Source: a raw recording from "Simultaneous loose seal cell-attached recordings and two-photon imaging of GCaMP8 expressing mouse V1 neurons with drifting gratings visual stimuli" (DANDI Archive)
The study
The authors express one green calcium sensor (jGCaMP8s, 8m, 8f, jGCaMP7f or XCaMP-Gf) by AAV in mouse primary visual cortex, image layer 2/3 by two-photon microscopy and record one neuron with a loose-seal pipette, to ask how quickly and sensitively each sensor reports action potentials.

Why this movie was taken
It is one of many such recordings, not chosen for what it shows. Sensor jGCaMP7f; lightly anaesthetised male mouse 478404, logged depth 129 µm. Top: fluorescence (gamma 0.7, fixed contrast). Bottom: same field, dF/F against each pixel's 25th percentile in this clip, black -8.8% to white +200.7%, smoothed, dim pixels damped. Recorded pyramidal neuron: about 48% from left, 61% from top of each panel. 0.42 µm per pixel. Excerpt of 59.53 s, 243 frames, each averaging 30 raw frames (about 0.25 s); authors' motion correction, no bleaching correction. Gratings drift for 2 s each, starting at 1.7 s (180°), 5.7 (135°), 9.7 (0°), 13.7 (135°), 17.7 (90°), 21.7 (270°), 25.7 (180°), 29.7 (90°), 33.7 (225°), 37.7 (225°), 41.7 (270°), 45.7 (45°), 49.7 (270°), 53.7 (45°), 57.7 (180°). Pipette-detected spikes (approximate counts): 9.1 s (3), 17.6 s (1), 25.5 s (5).

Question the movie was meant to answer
Does fluorescence change in the recorded neuron, other cell bodies or neuropil, and how does any change relate in time to the spikes and gratings?

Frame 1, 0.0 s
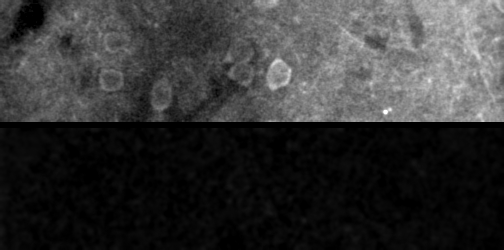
Layer 2/3 pyramidal neurons of mouse visual cortex lie here in a felt of axons and dendrites, the neuropil, crossed by blood vessels that exclude the sensor and probably account for the dark gaps. When a neuron spikes, voltage-gated channels let calcium in; jGCaMP7f binds it and brightens within tens to hundreds of milliseconds, then dims over several hundred milliseconds as pumps and buffers clear the calcium. Each soma appears as a ring because the sensor fills the cytoplasm and is largely kept out of the nucleus. The recorded neuron is the lower of two touching, dim somata, just beside the brightest ring in the field. That neighbour's brightness could mean more expression or higher resting calcium; one frame cannot separate them.

Drifting gratings will drive cells according to their orientation and direction preference, while the pipette gives the recorded cell's true spike times, so its fluorescence can be checked against known spikes. Neuropil signal would instead pool many processes, including inputs from elsewhere.

For now, before the first grating at 1.7 s, the network is quiet: the dF/F map is almost uniformly near baseline, with no soma or process standing out, which fits the absence of detected spikes.

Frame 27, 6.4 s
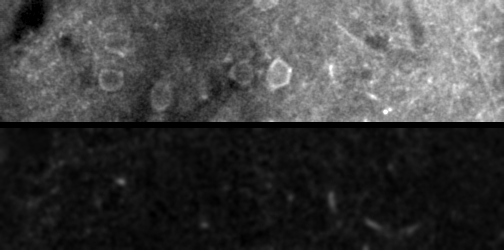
Calcium is now rising in scattered neuronal processes while the cell bodies stay quiet. By 6.4 s, 0.7 s into the 135° grating, several short segments to one side of the brightest soma stand out in dF/F, along with small spots elsewhere. The segments are probably stretches of dendrite or axon crossing the thin optical section. Their parent somata may lie outside the plane, so back-propagating spikes and local synaptic calcium entry cannot be told apart.

The neuropil between them has also lifted by about 10% since 5.9 s, a pooled signal that suits visual input spread over many fine processes. The grating is not the only cause of activity, however. Different processes brightened at 4.2 s, just after the 180° grating ended, and a spot beside the brightest soma at 5.4 s, before the 135° one began. Each was gone within about a quarter of a second, so these are brief events, and some are probably spontaneous. The first 180° grating itself left the neuropil unchanged.

The recorded neuron shows no rise, matching its silent pipette. Its touching partner is unchanged apart from the lift it shares with the neuropil.

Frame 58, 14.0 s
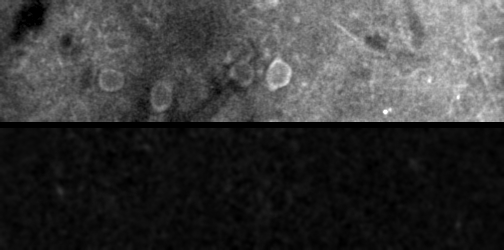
The recorded neuron gives its first calcium response: at 9.1–9.3 s, as the pipette detects about three spikes, its soma lights as a ring roughly 30–35% above rest. Calcium entering with each spike adds up in the cytoplasm, and the sensor-poor nucleus stays dark. The ring falls to about 10% by 9.6 s and is nearly gone by 9.8 s, so clearance and sensor release together take only a few tenths of a second. Its partner and its brightest neighbour do not join in. The spikes came about 0.6 s before the 0° grating, so that stimulus did not trigger them.

The neuropil stays raised by about 10% through the 135° grating and is back at rest by 8.4 s, 0.7 s after offset, as expected of pooled visual input decaying with the sensor. The 0° grating evokes no comparable rise. Just after it ends, at 12.1–12.5 s, a branching process near the large vessel at the left edge and a long one beside a right-hand vessel brighten together, with a weak general lift. This could be an offset response or spontaneous input; one event cannot say.

By 14.0 s, 0.3 s into the second 135° grating, the network is near rest.

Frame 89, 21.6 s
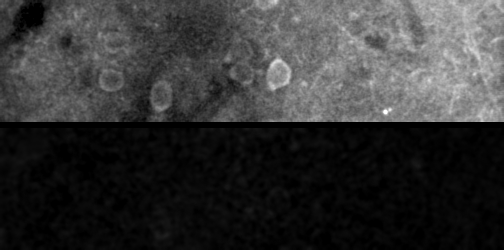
A single spike at 17.6 s probably gives the recorded neuron a small calcium response. Its soma steps up by about 10% between 17.5 and 17.7 s, more than twice the simultaneous change in neuropil. Three spikes gave about 34% here, so 10% is a plausible size for one. The tail cannot be read, because the neuropil then rises around the cell.

That rise belongs to the 90° grating, which starts at 17.7 s: neuropil climbs by about 10% between 18.0 and 18.9 s and largely falls away again by 19.2 s, probably pooled visual input. The second 135° grating, by contrast, evokes no such rise, and the segments bright at 6.4 s stay dark throughout it. Repeating one direction therefore does not guarantee a response, which weakens orientation as the cause of that earlier activity and points to a state-dependent drive.

A short process just beyond the recorded neuron and its brightest neighbour flashes at 17.7 s and again at 18.9 s. It is unlikely to be a dendrite driven by the recorded cell: it did not light during the three-spike burst at 9.1 s, and it relights at 18.9 s without a spike. A passing axon or another cell's dendrite fits better.

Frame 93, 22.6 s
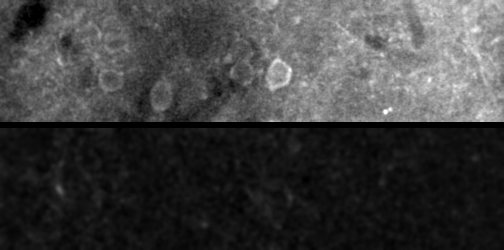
The neuropil becomes slightly more active as the 270° grating starts at 21.7 s, by about 6% on average over the stimulus, and one cell body stirs just beforehand. The oval soma beside the dark vessel shows a faint dF/F ring that is already rising at 21.6 s and reaches about 13% at 21.9 s, well above the neuropil around it, then halves within a quarter of a second. The ring shape and brevity suit one or a few spikes. Because it began as or before the grating appeared, it was probably spontaneous.

One process, beside the small dark gap near the left-hand somata, is faint at 22.4 s and brighter at 22.6 s, about 0.9 s into the stimulus. Its rise over successive views suggests accumulating calcium, probably in a dendrite or axon whose soma is out of plane. A different short process at 21.9 s and a spot at 22.1 s each lasted only one view, so these inputs are not firing together.

The recorded neuron stays flat, consistent with its silent pipette. The grating so far evokes weak, pooled activity rather than clear spiking in the somata in view.

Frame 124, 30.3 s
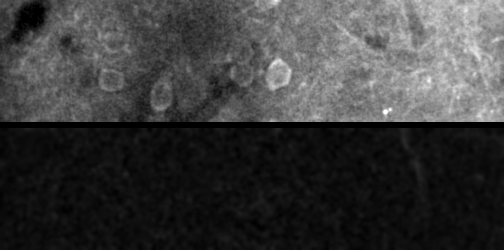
The recorded neuron now gives its strongest calcium response. At 25.6 s, with its burst of about five spikes, the whole somatic ring and a small cytoplasmic corner double in brightness, about 105% above rest, while its neighbours stay put. The signal halves within about 0.3 s, is near 20% at 26.6 s and merges with background after 27.5 s. Three spikes earlier gave about 34%, so five gave more than a proportional rise. jGCaMP7f sums closely spaced spikes supralinearly in cerebellar axons (PMC12045362), which may explain this, although the spike counts are approximate. The burst came about 0.2 s before the 180° grating, so that stimulus did not trigger it.

A thin process far from this cell lights at 25.6 s as well, and a long straight one at 26.6 s; their sources are unknown. At 28.0–28.5 s, after that grating ends, the branching process near the left-edge vessel and the long one beside a right-hand vessel light again, as at 12.1–12.5 s, with the neuropil up by roughly 10%. Both episodes followed a grating's end by about half a second, which suits a shared offset or spontaneous input.

Another process runs along a vessel at 30.3 s, 0.6 s into the 90° grating.

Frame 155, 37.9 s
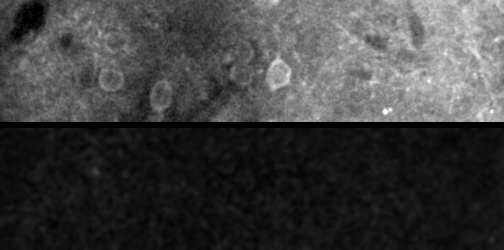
The network makes a modest, scattered calcium rise around the first 225° grating, then settles. The neuropil lifts by several per cent, reaching its peak at about 34.2–34.4 s. A beaded, axon-like process near the vessels beyond the brightest soma brightens by about 20% during the stimulus, and by 35.4 s more short segments stand out around it; one is also visibly brighter in raw fluorescence, which supports a real rise. They are quiet by 36.7 s, about 1 s after offset. These are probably axons or dendrites of mixed origin, perhaps visually driven.

The strongest local event comes after the stimulus. At 36.2 s, about half a second past offset, a tapering process ending in a bright spot beside a right-hand vessel flashes and fades within about a quarter of a second, perhaps an offset response.

Earlier, between gratings at 32.7 s, a thin process beside a left-hand soma brightens without that soma rising, so it may be a passing axon rather than its dendrite. At 37.9 s, 0.2 s into the repeated 225° grating, a small spot near those somata glows at the same place as at 33.9 s. Two coincidences do not establish tuning. The recorded neuron stays flat, matching its silent pipette.

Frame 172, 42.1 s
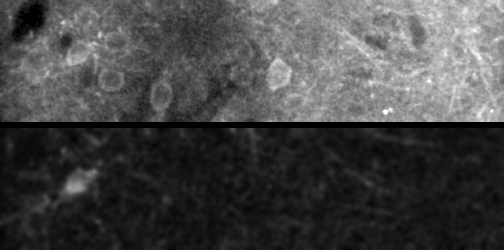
A previously inconspicuous neuron among the left-hand somata, just below the small dark gap, now gives the strongest response so far from any cell but the recorded one. It appears as a faint ring at 40.6 s, climbs through 41.3 s and peaks at about 90% at 41.8 s, with thin processes running out from both ends; by 42.1 s it is just past its peak. The build-up probably reflects several spikes whose calcium entry summed in soma and dendrites. It began between gratings and peaked as the 270° stimulus started, so that stimulus did not cause it. The tissue has been moving slowly in depth since about 28 s and is bringing this cell into the plane, so earlier firing may have gone unseen; drift this slow cannot produce the rise itself.

The spot noted at 37.9 s lies at this cell's process tip and glowed before the soma rose. It could be its dendrite receiving input, or a neighbouring axon.

During the repeated 225° grating the neuropil rises by roughly 10%, and the beaded, axon-like process near the vessels brightens by 25–30%, as it did in the first. It fades by 40.1 s. This recurrence supports visual drive. The recorded neuron stays flat, matching its silent pipette.

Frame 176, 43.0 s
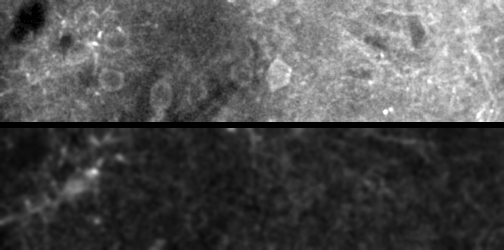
The neuropil now makes its largest rise so far, climbing from about 2% to 22% between 41.8 and 43.0 s, across the whole field, as the 270° grating drifts. That onset, a few tenths of a second after the stimulus appears, and the gradual climb suit pooled visual input to many fine processes. A V-shaped process and several puncta near the left-hand somata brighten with it. In other V1 recordings under light anaesthesia, neuropil likewise responds to gratings more strongly than somata do (PMC5519560).

The left-hand neuron follows its own course. Its first transient halves within about half a second and is only faint at 42.6–42.8 s, as pumps clear calcium and jGCaMP7f releases it. At 43.0 s it partly recovers in a single step, by more than 20 percentage points while the neuropil stands still, just as processes on both sides light up. Simultaneous brightening along that axis suggests spikes back-propagating into dendrites, whose small volume favours large calcium changes. The process leading away from the dark gap has small side bumps, possibly spines.

The brightest point sits at the soma's opposite end, and could be a proximal dendrite or a touching neurite. The recorded neuron shows nothing beyond the surrounding neuropil rise, consistent with its silence.

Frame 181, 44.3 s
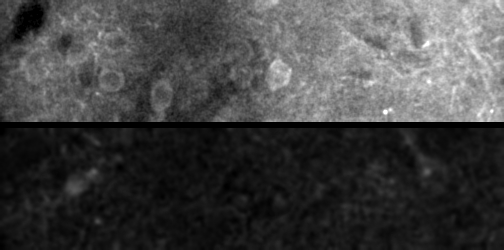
The left-hand neuron clears the calcium from its second transient while the grating-linked neuropil response peaks around it and then collapses. Between 43.0 and 43.5 s its soma, the bright point at its end and the bumpy process all dim, and the shared timing supports soma and process belonging to one cell. Nearby puncta and the V-shaped process keep their brightness for as long as the 270° grating lasts.

The neuropil reaches about 27% at 43.8 s, as the grating ends, and drops to 9% by 44.3 s. The puncta and the V-shaped process fade on the same schedule, which supports visual drive to these fine processes. No reversal of the slow tissue drift accompanies the change. The soma seems to re-emerge at 44.3 s only because its surroundings have darkened: its own signal has kept falling slowly, so this is residual calcium rather than new firing.

A process ending in a bright spot beside a right-hand vessel appears at 44.0 s, 0.3 s after the grating ended, and fades over the next view. It is at the same place as the flash at 36.2 s, which also followed a grating's end, so it may carry an offset response, though two events are few. The recorded neuron stays silent, with no rise of its own.

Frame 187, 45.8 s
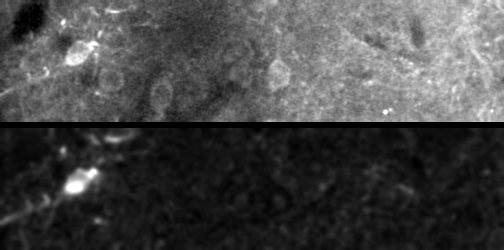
The left-hand neuron now fires what is probably a sustained burst, giving its third and largest calcium transient. Its soma is at its dimmest at 44.5 s, so the slight glow at 44.3 s was probably residual calcium. It then climbs through every view from 44.8 to 45.8 s, as expected if spikes add calcium faster than it is cleared. Neighbouring soma rings stay similar, so focal movement cannot explain the somatic rise. The rise began about 0.9 s before the 45° grating, which therefore did not trigger it; late input after the 270° grating or spontaneous drive remain possible.

The bumpy process relights from 45.3 s and strengthens by 45.8 s, again following its soma, which supports it being this cell's dendrite, probably spiny. Back-propagating spikes could produce this, though sharper puncta suggest a focal shift contributes to the apparent lag. A curved process beyond the dark gap brightens from 45.5 s; its parent is unknown.

The recorded neuron and most neuropil stay quiet, so this activity is not network-wide.

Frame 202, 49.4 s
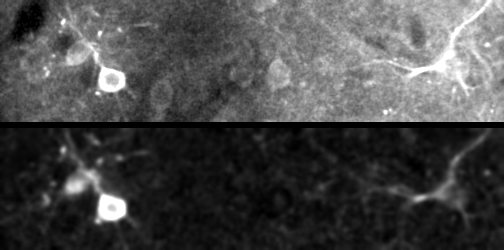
Several neurons beyond the first now become active between gratings. The soma beside the left-hand neuron, until now a dim ring, saturates the dF/F scale between 48.7 and 49.4 s. Because it was already in focus, this is probably a real calcium influx from a strong spike burst. Its sensor-poor nucleus stays darker, while a thick dendrite and thin basal ones light up with it, consistent with back-propagating spikes. That dendrite passes the first neuron's bright end point, so signal there now mixes two cells.

The first neuron's third transient decays to less than half by 47.2 s, rebounds at 47.7 s as the 45° grating ends, rises again at 49.0 s and is falling at 49.4 s, suggesting repeated bursts.

During that grating the neuropil sits near 15%, and the beaded process near the vessels brightens again by about 20%. It did so in both 225° gratings, which share this axis, so orientation-tuned input is becoming plausible.

Far to the right, a large branching dendrite, probably near its soma, appears at 49.4 s. The vessel-side process ending in a spot, seen at 36.2 and 44.0 s, flashes at 47.7 s. Both 49.4 s responses precede the 270° grating, so shared spontaneous input is possible. The recorded neuron stays silent and flat.

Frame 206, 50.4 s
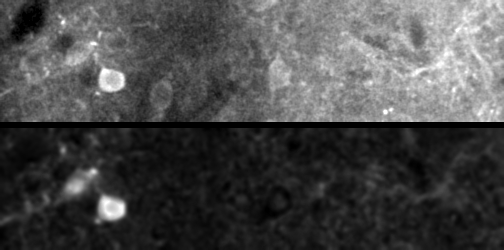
The strong activity between gratings ends, and two neurons clear their calcium while the 270° grating, on since 49.7 s, raises only the neuropil, from about 8% to 14%. The second left-hand neuron peaks around 49.7–49.9 s, when even its nuclear region saturates the dF/F scale, so the true peak is unknown. Glow from cytoplasm above or below the nucleus could fill that centre, as could calcium reaching sparse nuclear sensor. By 50.4 s the soma is below saturation, with a dimmer centre again.

Its thick dendrite fades sooner, being faint by 50.2 s. The focal plane is steady over this second, so this is probably real decay: thin dendrites usually clear calcium faster because of their high surface-to-volume ratio. The right-hand branching dendrite declines too, to about half by 50.4 s.

The first neuron dims only slightly. Its bright end point outlasts the neighbour's dendrite, so that signal is not simply the neighbour's. The bumpy process on its opposite side relights from 49.9 s without a matching somatic rise, so local input to that dendrite is possible. The recorded neuron stays flat and silent.

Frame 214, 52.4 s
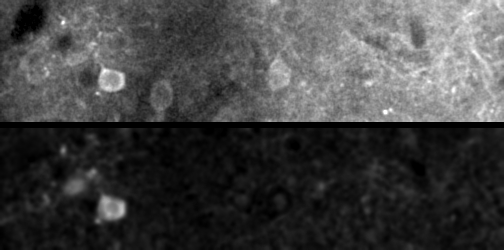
The second left-hand neuron clears its first calcium load during the 270° grating, then fires what is probably another strong burst just after it ends. Its soma dims steadily from 50.4 s to only a faint glow at 51.7 s, as grating offset arrives. By 52.2 s its cytoplasm is again close to saturating dF/F around a darker nucleus, and the thick dendrite relights from the soma's apex. This repeat strengthens the case that they are one cell, probably with spikes back-propagating. By 52.4 s the soma has dropped by almost half and the dendrite is nearly gone, so the burst was probably brief.

Both bursts began outside the grating. Spontaneous input, suppression by the 270° stimulus or an offset response could explain that, and two events cannot separate them.

The neuropil does the opposite: it stays at 14–19% until the grating ends, then falls to about 7% by 52.4 s. So the stimulus reached this patch while the cell was being cleared of calcium.

The first neuron shows no matching burst; its soma mostly fades, so the two are not firing in lockstep. Its bright end point brightens when the neighbour's dendrite does, as expected where two cells overlap. The recorded neuron shows no clear rise, consistent with its silent pipette.

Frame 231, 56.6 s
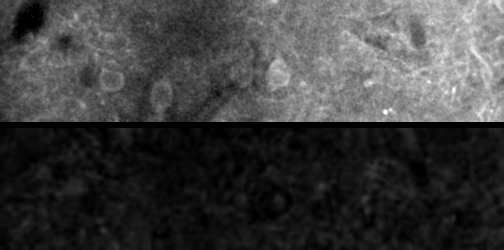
The left-hand pair completes its strongest alternating activity, then both cells clear their calcium during the 45° grating. The first neuron rises at 52.6 s and by 53.1 s nearly saturates dF/F, with a thin process lit at its lower end, consistent with a spike burst invading a dendrite, while its neighbour fades. The neighbour is bright again by 53.6 s and peaks at 53.9 s, so it probably fired once more; the focal plane is steady and its ring was in focus throughout.

The grating came on at 53.7 s. The first neuron's burst preceded it, and the neighbour's rise was already nearly complete at 53.6 s, so it too began before the stimulus. By 54.6 s the neighbour is faint, whereas the first neuron takes about 1 s to halve and dims gradually until 56.6 s, perhaps because of a larger calcium load or a few late spikes.

The beaded process near the right-hand vessels brightens again from 54.1 s and fades after 56.1 s, just past offset. It has now risen in both 225° and both 45° gratings and least in the other directions, so it may be an axon or dendrite carrying input tuned to that axis, although slow drift inflates its dF/F. The recorded neuron stays silent and flat.

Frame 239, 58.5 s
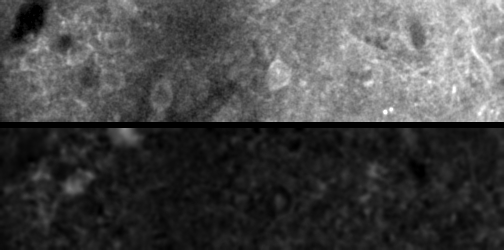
The left side of the network is probably starting a new calcium response, 0.8 s into the 180° grating that began at 57.7 s. Until then both left-hand cells stay near rest. The first neuron reappears faintly at 58.3 s and is clearer by 58.5 s, with processes nearby. A second soma, cut by the field edge, brightens abruptly at 58.5 s, more strongly than the first. This timing suits visually driven spiking, but the first cell often fired without a stimulus, and neither cell visibly responded in the sampled views of earlier 180° gratings.

A nearby soma ring, sharp at 58.3 s, blurs at 58.5 s while other outlines appear, so a focal shift probably inflates these rises.

Separately, a spot beside the right-hand vessels brightens from 57.3 s, peaks around 57.8 s and is gone by 58.3 s. It may be a bouton or dendritic segment; its rise preceded the grating. The recorded neuron stays flat, matching its silent pipette.

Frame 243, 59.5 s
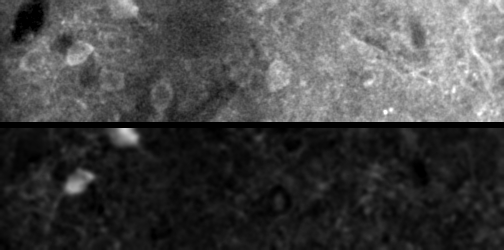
Two neurons on the left, the first one and the soma cut by the field edge, take on calcium again late in the 180° grating, probably from renewed spiking. The edge cell peaks at 58.8 s, its exposed cytoplasm near saturation and a thin dendrite lit beside it. It decays through 59.3 s, then rebounds at 59.5 s with the dendrite faintly visible again. The first neuron is faint at 59.0 s, when a slightly different set of outlines is in focus, so that dip may be partly optical. By 59.5 s it is bright in raw fluorescence too, with its lower process relit, while nearby rings show no matching dF/F rise; a focal shift alone is therefore unlikely.

The joint late rise, 1.8 s into the stimulus, could be visual drive or shared spontaneous input, and the clip ends before offset. The neuropil is only slightly raised. The recorded neuron stays flat and silent. Over the recording its calcium followed its own spikes: about 34% for three at 9.1 s, about 105% for five at 25.5 s, and probably 10% for one at 17.6 s. The large later transients belonged to other cells, without reliable grating locking, whereas the neuropil rose with many of the gratings.

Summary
Spikes in layer 2/3 neurons open voltage-gated calcium channels; jGCaMP7f brightens as calcium binds and dims as it is cleared. The recorded soma lit as a ring with its own bursts: about 34% above rest after three spikes (9.1–9.3 s) and about 105% after five (25.6 s), each halving within about 0.3 s. Around it, fine processes flashed briefly (6.4, 12.3, 28.3, 36.2 s), and the neuropil rose with many gratings, most in the 270° grating at 41.7 s.

From 40.6 s, a left-hand neuron produced repeated somatic transients, with peaks at 41.8 and 45.8 s and flanking processes active at 43.0 s. Its neighbour joined at 49.0–50.2 s, saturating the dF/F scale; it rose again at 52.2 and 53.6–53.9 s, while the first neuron was active from 52.6 s. Thick and thin processes lit with these somata, probably through back-propagating spikes. A right-hand branching dendrite was active at 49.4 s. The first neuron and a cell at the field edge were active from 58.5 s.

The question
Largely answered. The recorded neuron's fluorescence rose with each burst, within the time resolution of about 0.25 s, and was otherwise flat apart from surrounding neuropil. The single spike at 17.6 s coincided with a 10% step, probably a real response, though neuropil rose straight afterwards. Five spikes gave more than a proportional rise; jGCaMP7f sums closely spaced spikes supralinearly in other neurons (PMC12045362). None of these spikes was triggered by a grating: all preceded one.

Neuropil rose during gratings by about 5% on average, up to about 16% (mean over a stimulus), over about 0.7 s, and fell after offset; this is probably visual input. It was unreliable: the same direction gave about 10% once and nothing the other time (135°, 90°). Other somata changed far more (41.8, 45.8, 49.4–50.4, 52.2, 53.1, 59.5 s) while the recorded cell was silent. Many of those rises began between gratings; the 58.5–59.5 s responses fell within one, without repetition.

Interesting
1. Apart from the recorded cell's burst, strong somatic activity appeared only after 40 s. The tissue drifted slowly in depth from about 28 s: the brightest soma changed from ring to filled profile, the recorded soma blurred, and the first left-hand neuron came into focus, so its earlier firing could have been missed. The second was in focus from 0.0 s yet quiet until 48.7 s, so focus alone cannot explain its onset. Lightening anaesthesia could; this is a guess. A static red marker, EEG and pupil tracking would test it.

2. The left-hand neighbours often burst at different times (45.8 versus 49.4 s; 52.2 versus 53.1 s), and all three bursts of the second began outside gratings. Different inputs, stimulus suppression or offset responses are possible. Confidence in the differing timing is moderate, in any cause low. Many repeats with blank trials, then paired recordings, would separate these.

3. A beaded, axon-like process near the right-hand vessels brightened in both 225° and both 45° gratings (about 14–25%) and by no more than about 10% in any of the other eleven. This suggests input tuned to one orientation, independent of direction. It was picked out afterwards from many processes and all four trials fell late, during the drift, so confidence is moderate. Randomised repeats would test it.

